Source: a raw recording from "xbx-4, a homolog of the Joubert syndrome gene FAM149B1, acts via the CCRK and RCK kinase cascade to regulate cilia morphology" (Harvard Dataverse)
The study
Xbx-4 is the worm homolog of the Joubert syndrome gene FAM149B1. The authors filmed GFP-tagged XBX-4 in sensory cilia of live worms, wild type or dyf-18 mutant (DYF-18 is the worm CCRK kinase), to make kymographs and measure particle velocities.

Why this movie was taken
It is one of many recordings of AWA, amphid and phasmid cilia. The deposit includes movies used for kymographs and others filed as not moving or discarded; which group this one belongs to is not stated. It shows a dyf-18(ok200) head at the cilia of the AWA olfactory neuron. Grey is XBX-4::GFP, from a gpa-4-derived AWA promoter (inferred from the file name); dendrites and tissue autofluorescence may also appear. Single-plane, one channel (488 nm), 210 frames 0.301 s apart, 0 to 62.9 s, 0.133 µm per pixel. No stimulus is recorded; age, immobilisation and orientation are unknown. Contrast is fixed (gamma 0.58), bright spots may clip, and bleaching is uncorrected. The stack was probably motion-aligned, so shifting black edges and whole-image jumps or rotations can be artefacts.

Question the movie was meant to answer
How is XBX-4::GFP distributed in AWA cilia of a dyf-18 mutant, and does any of it move along them over about a minute?

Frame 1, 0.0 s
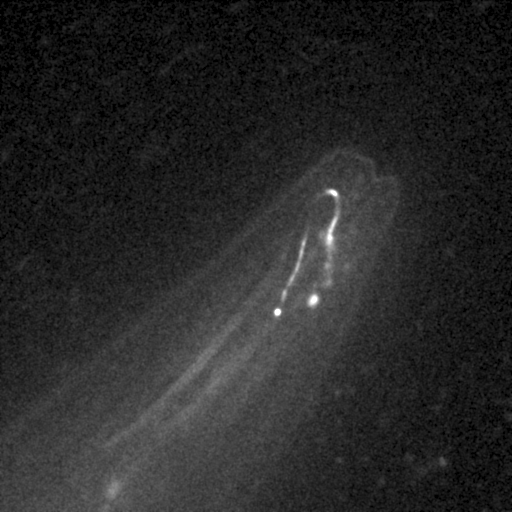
The two AWA olfactory neurons, left and right, each send a dendrite to the nose and end in a sensory cilium, a microtubule-based antenna carrying odorant receptors. AWA cilia are normally elaborately branched. They are built and maintained by intraflagellar transport (IFT): kinesin-2 motors carry cargo from the base toward the tip, and dynein brings it back. In other work, CCRK and RCK kinases restrain ciliary length, and losing DYF-18 elongates cilia (PMC9391949). With DYF-18 missing, the question is where XBX-4 settles, and whether any of it still travels along the shaft.

At the start, XBX-4::GFP fills two long arms, each with a bright spot at its posterior end. One arm is slender and beaded. The other is dim and patchy behind, with a bright mid-shaft accumulation and a strongly labelled bend near the nose. A faint, blurred curve runs from that bend to the anterior end of the slender arm. The arms could therefore be two cilia, each based at its spot, or one elongated cilium that turns at the nose and doubles back, making the slender arm's spot a distal tip. Neither arm shows obvious branching, though a single plane may miss branches. Faint strands behind are probably dendrites or other processes. One frame cannot distinguish stationary from moving protein.

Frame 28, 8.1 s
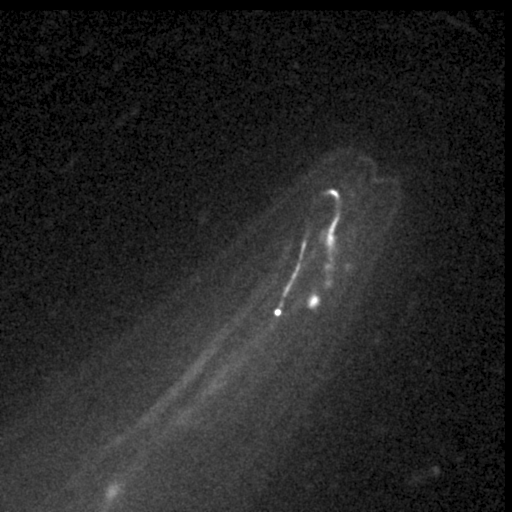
XBX-4 is travelling along the slender arm in one direction: beads enter from the end nearest the nose and run posteriorly to the bright spot at about 0.9 µm/s, the pace of motor-driven IFT. No comparable stream runs the other way, so losing DYF-18 does not stop directed XBX-4 transport. The changing beaded look is the passage of successive trains, and by 8.1 s they sit close enough together to give a smoother line almost to the spot. Tilt or noise could not produce beads that keep one direction and speed over several micrometres.

The other arm keeps its bright spot, mid-shaft accumulation and bend, yet fainter trains move there too, from the mid-shaft toward the nose at about 0.7 µm/s. Movement up one arm and down the other fits a single cilium bent like a hairpin, with anterograde trains running from the broad spot, round the bend and back to the compact spot. On that reading the compact spot is the ciliary tip, where cargo collects. If it were a base, this cilium would show only retrograde trains.

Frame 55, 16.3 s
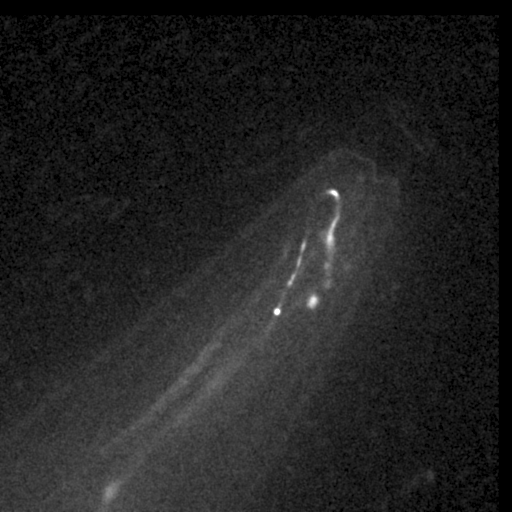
Trains keep carrying XBX-4 down the slender arm toward its compact spot, now at about 1.0 µm/s, so a train needs roughly ten seconds to cover the labelled 10 µm or so. Beads and dim stretches come and go as trains pass. By 16.3 s one bright patch has come within about 5 µm of the spot, another follows nearer the nose, and the stretch beside the spot is dim behind the trains that have just arrived. The spot stays compact and bright, as expected where cargo is delivered, though it is clipped and cannot report modest gains or losses.

The other arm again carries faint trains from its mid-shaft toward the bend, at about 0.8 µm/s, through accumulations that themselves stay in place. Some XBX-4 there is therefore held or exchanging slowly while some passes by. A faint strand lies behind the compact spot. It could be a dendrite passing close by and does not show that the spot is a ciliary base, while the direction of transport favours a tip.

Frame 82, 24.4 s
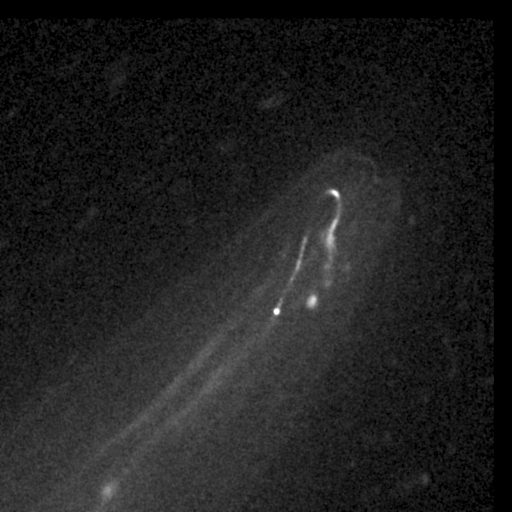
A bright train of XBX-4 enters the slender arm from its nose end at about 20.5 s and moves steadily toward the compact spot, so that by 24.4 s it lies about 7 µm away. Two strong trains ahead of it pass through the middle of the arm between about 19 and 22 s. Once they have moved on, the stretch nearer the spot carries only a thin, dim line. The patches that seem to change place are thus trains following one another at uneven spacing, at about 1.0 µm/s, rather than protein diffusing or the shaft tilting. Successive arrivals leave no visible build-up in the shaft.

The other arm keeps its mid-shaft accumulation and labelled bend, with faint trains still passing toward the bend at about 0.8 µm/s. Its mid-shaft pool has a faint, broad flank, possibly a swelling or short branch slightly out of focus, so XBX-4 may be retained there by local ciliary structure.

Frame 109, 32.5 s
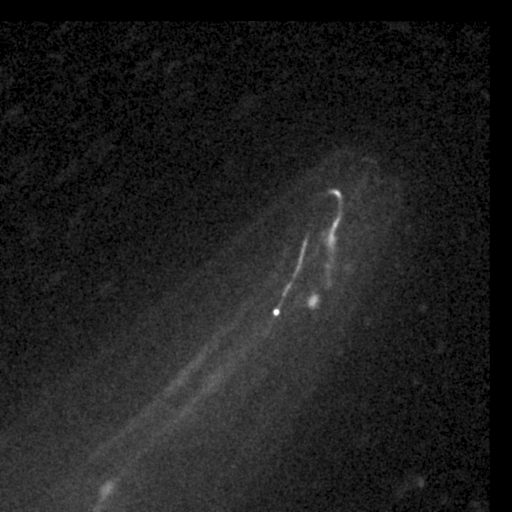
Trains continue to bring XBX-4 into the slender arm from its nose end and run to the compact spot at about 0.95 µm/s. The arm looks patchy at 25.9 s and beaded at 28.3 s because several trains occupy it at once. By 32.5 s it looks smoother, with more XBX-4 in the part nearest the nose, where trains enter, than in the part beside the spot. The labelled end stays put, so cargo moves along an existing axoneme rather than the axoneme growing or shortening. That labelled end is probably not the ciliary tip, since trains appear there already moving. It is more likely where the shaft rises into focus after the bend.

The other arm holds XBX-4 at its posterior spot, mid-shaft and bend. Train movement from mid-shaft toward the nose is weaker here, at about 0.6 µm/s, and hard to see against the bright retained pool. The dim posterior part shows no resolvable movement, which may reflect its blur rather than stillness.

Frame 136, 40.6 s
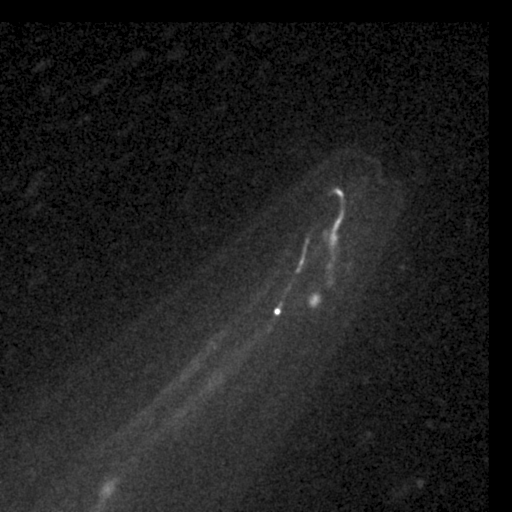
The slender arm clears one group of XBX-4 trains and takes in the next. Several trains run toward the compact spot at about 1.0 µm/s, and the last of them reaches it close to 40 s. Behind it few trains follow for a few seconds, leaving only a thin, dim signal over the 5 µm or so nearest the spot. The bright stretch with an abrupt edge at 40.6 s is the front of the next group, which has come in from the nose end. This is therefore uneven spacing between trains, not a transport block or lasting accumulation.

A very faint line continues past the slender arm's labelled end and curves toward the bend of the other arm, which supports one continuous, looping cilium whose connecting stretch lies out of focus.

The other arm keeps its main pools, and its trains move from mid-shaft toward the nose at about 0.6 µm/s. The faint flank beside the mid-shaft accumulation remains about a third as bright as that accumulation, as before, so it is a stable feature rather than a new spot. The bend looks shorter, probably through focus and fading.

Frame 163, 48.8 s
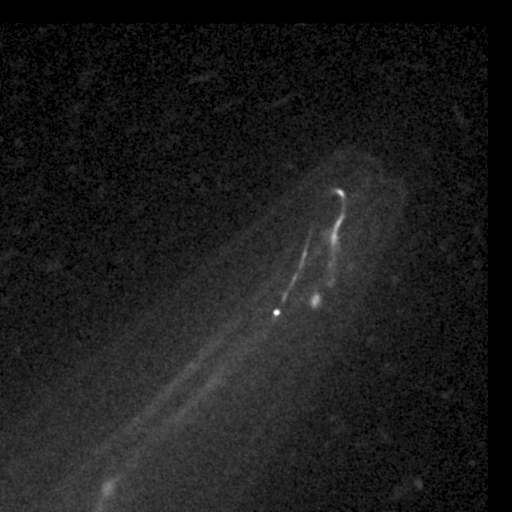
The next group of trains moves into the emptied part of the slender arm, so XBX-4 refills it from the nose side and not from the compact spot. At about 0.85 µm/s the trains spread through the middle of the arm by 44 s, and the first reach the spot a few seconds later. By 48.8 s beads lie within about 2 µm of the spot, while the stretch that had been bright is thinner because its trains have moved on. The gap closed as trains arrived, so no lasting block formed. This filling order is what anterograde transport toward a tip would give, and the opposite of cargo entering from a base at the spot.

The label tapers a little beyond the arm's earlier anterior end, which fits a shaft that continues out of focus toward the bend better than growth.

The other arm keeps its posterior, mid-shaft and bend pools, with weak movement toward the nose at about 0.6 µm/s. The flank beside the mid-shaft pool persists. Its steadiness suggests a real local structure, but does not say whether it is a branch.

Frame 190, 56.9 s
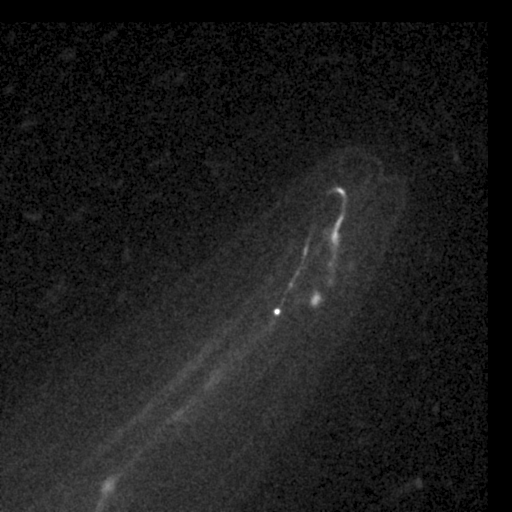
XBX-4 keeps moving down the slender arm in separate trains, at about 1.1 µm/s. A broad group passes through the half nearest the spot and reaches it between about 51 and 55 s, a sparse stretch follows, and new trains then come in from the nose end. At 56.9 s one train is about 4 µm from the spot and a brighter one about 9 µm away, joined by thin, dim signal. The near-spot stretch fills and empties as trains cross it, so it is no fixed exclusion zone.

In the other arm a train can be followed from the mid-shaft accumulation toward the bend between about 50 and 57 s, moving forward at roughly 0.6 µm/s. XBX-4 thus leaves or passes through the mid-shaft pool while most of that pool stays. The posterior spot and mid-shaft pool both brighten by a third or more within about a second just after 48.8 s. A change this sudden in two distant places is a focus shift, which also explains why the bend shows more of its curved end again.

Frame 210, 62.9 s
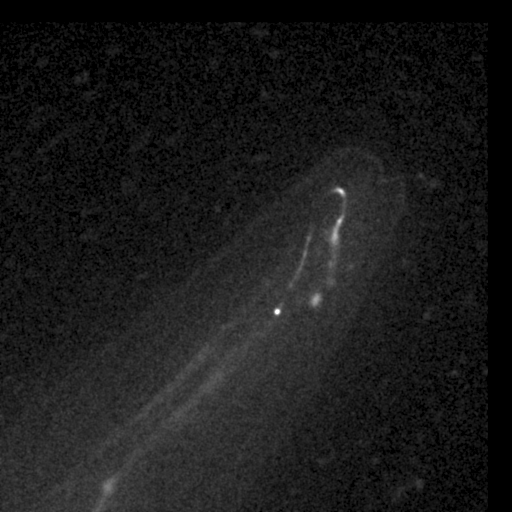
The slender arm ends the minute still delivering XBX-4 to the compact spot. Trains run toward it at about 1.2 µm/s, including one that crosses the middle of the arm near 59 to 60 s. By 62.9 s the last few micrometres beside the spot are sparse again, because the trains just ahead have arrived and the next are still in the middle of the arm. This stretch repeatedly empties and refills from the nose side, and it usually holds less XBX-4 than the rest of the arm. Trains speed up as they near the spot, from about 0.8 to 1.2 µm/s over the whole minute, which spreads them out and would account for part of that dimness.

The other arm keeps its posterior, mid-shaft and bend pools, but its signal is now too faint to follow trains reliably.

Over the minute, XBX-4 travels toward the nose in one arm and away from it in the other, most simply one elongated cilium doubled back on itself. The slender arm's signal falls by about two thirds. Bleaching probably explains most of this, but some real loss cannot be excluded. The motor, and any difference in speed from wild type, remain unestablished here.

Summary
AWA cilia are sensory antennae built and supplied by IFT, in which kinesin-2 carries cargo from the base outward and dynein returns it. Without DYF-18, XBX-4 labels two long arms. In the slender arm, trains of XBX-4 run throughout the minute from the nose end to a compact posterior spot, roughly one every 3 s, speeding up from about 0.8 to 1.2 µm/s. In the other arm, fainter trains run from a mid-shaft accumulation toward the nose at 0.6 to 0.8 µm/s. A faint curve joins the two arms at the nose. The simplest reading is one elongated, unbranched cilium bent like a hairpin: it starts near the broad posterior spot, turns at the nose and ends at the compact spot, which is then probably its tip.

The smooth, patchy and distal-rich states of the slender arm are trains at different spacing. The mid-shaft and bend pools stay in place. Shaft signal falls by about two thirds while background falls by about half, so bleaching explains much of the loss, but not certainly all of it.

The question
The movie answers both parts for this animal. XBX-4 lies along both arms and concentrates at the two posterior spots, at mid-shaft and at the bend. Some of it moves, directionally and at IFT-like speed. In the slender arm no stream in the opposite direction rises above noise, so returning XBX-4 is absent, sparse or too dim to see. In other C. elegans cilia, anterograde IFT speeds up from about 0.77 to 1.2-1.3 µm/s between middle and distal segments, while retrograde speed stays near 1.1-1.3 µm/s (PMC3112216). The acceleration here fits anterograde transport, although AWA cilia lack clearly demarcated segments (PMC9391949). The motor is inferred, not shown. In two wild-type recordings from the same deposit the AWA cilia branch near the nose and do not resolve into clear trains, so speeds cannot be compared from these movies.

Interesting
First, the cilium appears to overshoot the nose and grow back posteriorly. Loss of DYF-18 elongates C. elegans cilia (PMC9391949), and another dyf-18 recording in this deposit also shows long arms running back from the nose, with most trains moving away from the nose at about 1.7 µm/s and a few returning. I am fairly confident of the hairpin, but the connecting stretch is out of focus and no single train could be matched across it. A z-stack with a membrane marker and a transition-zone marker would decide which spot is the base.

Second, XBX-4 is sparse in the last few micrometres before the compact spot, on average about half the signal of the rest of the arm. Faster trains explain part of this. Whether the spot is a pool of delivered cargo that returns slowly is a guess. Photobleaching the spot and watching its recovery would test it.

Third, the mid-shaft pool and its faint, stable flank persist while trains pass. They could mark a short branch or membrane swelling holding XBX-4, with low confidence. A membrane marker or electron microscopy could decide, compared with wild type.

